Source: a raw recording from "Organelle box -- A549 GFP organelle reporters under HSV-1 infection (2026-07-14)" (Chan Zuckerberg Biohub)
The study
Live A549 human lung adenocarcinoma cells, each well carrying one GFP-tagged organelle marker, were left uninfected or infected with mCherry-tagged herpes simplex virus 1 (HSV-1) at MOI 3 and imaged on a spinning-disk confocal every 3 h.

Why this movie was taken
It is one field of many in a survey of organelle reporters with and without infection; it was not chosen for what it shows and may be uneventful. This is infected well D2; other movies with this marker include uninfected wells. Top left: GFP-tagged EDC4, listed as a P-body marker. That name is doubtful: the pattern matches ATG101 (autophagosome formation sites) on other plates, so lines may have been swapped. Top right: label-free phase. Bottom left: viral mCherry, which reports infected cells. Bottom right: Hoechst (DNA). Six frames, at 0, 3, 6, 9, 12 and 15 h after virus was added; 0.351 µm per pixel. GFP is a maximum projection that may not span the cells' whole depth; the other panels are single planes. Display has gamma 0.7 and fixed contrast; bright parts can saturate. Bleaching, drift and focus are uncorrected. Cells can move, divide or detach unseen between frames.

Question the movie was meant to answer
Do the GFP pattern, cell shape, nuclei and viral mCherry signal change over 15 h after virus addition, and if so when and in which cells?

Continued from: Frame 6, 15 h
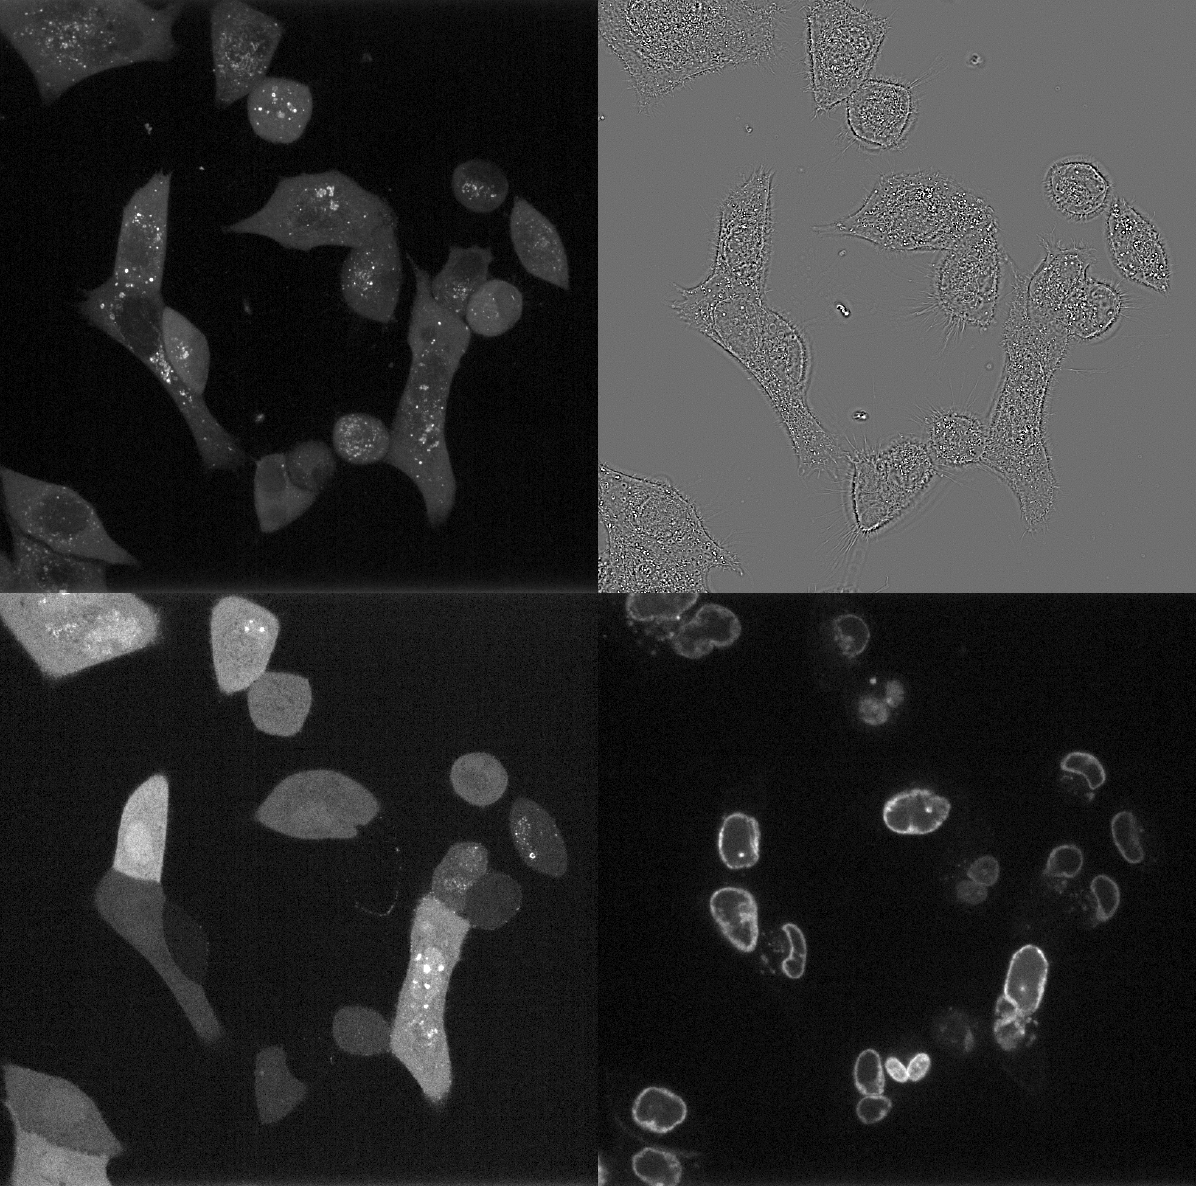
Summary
HSV-1 delivers its DNA to the nucleus and expresses its genes in waves there, and mCherry reports that expression. Viral mCherry was at background at 0 h and just detectable in one cell at 3 h. It strengthened and appeared in more cells at 6 h, was common by 9 h, and reached late cells at 12–15 h. Only the central cell's interior and the lower-cluster cell with bright, compact paired nuclei stayed without clear signal. The stagger could reflect unequal entry, slow starts or spread between neighbours; in other work, onset varied by more than 3 h among cells infected together (PMC5671993).

Nuclei changed alongside. From 6 h, and clearly by 9–15 h, Hoechst moved to the rim of many nuclei, probably as replication compartments displaced chromatin (as in PMC6832731), in some cells while mCherry was still barely detectable. Between 6 and 9 h, two positive cells each merged with a dark neighbour, probably by fusion. The epithelial island began to separate by 3 h, and cell cover fell from about 50% of the field to 25% by 15 h. Cells later re-extended, contracted or rounded whatever their mCherry level, so they remained contractile and adhesive. GFP puncta persisted in most cells. No rupture or clear death was seen.

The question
The movie answers partly. mCherry answers clearly: one faint cell at 3 h, confirmed at 6 h, many at 9 h, almost all at 15 h. Nuclei give a good answer: rims appear from 6 h and are strong at 12–15 h, while the two dark cells keep more filled nuclei and nuclei in uninfected wells rarely show rims. Single planes leave some focus doubt. Shape changes early and partly reversibly, and follows mCherry poorly cell by cell. At well level it does go with infection: three uninfected fields went from 52–59% to 79–88% cover over 15 h, while two other infected fields lost almost half of theirs. The central cell retracts without detectable expression, so infection too weak to see or signals from neighbours may contribute. GFP puncta per area fall no faster than in uninfected wells, so there is no clear infection effect on their number. Diffuse GFP falls about 40% here, against 2–23% in uninfected fields, possibly through host shutoff; bleaching contributes an unknown part. One positive lower-cluster cell lost most puncta between 6 and 12 h, but its dark neighbour also had few. Marker identity remains unresolved.

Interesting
1. At the top left and on the right, mCherry confined to one cell at 6 h fills a formerly dark neighbour as well at 9 h, with no internal border in phase; at the top left the step in diffuse GFP also vanishes. The lower-left pair stays separate through 15 h. This suggests selective virus-induced cell fusion. Fairly confident at the top left, moderately on the right; overlap is the main alternative. Test: membrane labelling with minutes-scale imaging, or mixing differently labelled cells.

2. mCherry is brighter over many nuclei, about 1.2–1.4-fold in the upright cell at 12–15 h and up to about 1.7-fold in the stretched body at 15 h, and bright foci lie over nuclei from 9 h. They could be capsid assembly sites or protein aggregates, as improperly tagged VP26 capsid protein forms (PMC3432071), or deposits above the nucleus. Moderately sure of the overlap, unsure of identity. Test: z-stacks, capsid and lysosome staining, and a polymerase inhibitor.

3. The dark central cell carries a beaded mCherry line along its edge at 15 h, hinted at 12 h. This could be virions or debris held on its surface or retraction fibres, without productive infection. Fairly sure of the line, unsure of its meaning. Test: surface glycoprotein staining without permeabilisation, neutralising antibody, and longer imaging.

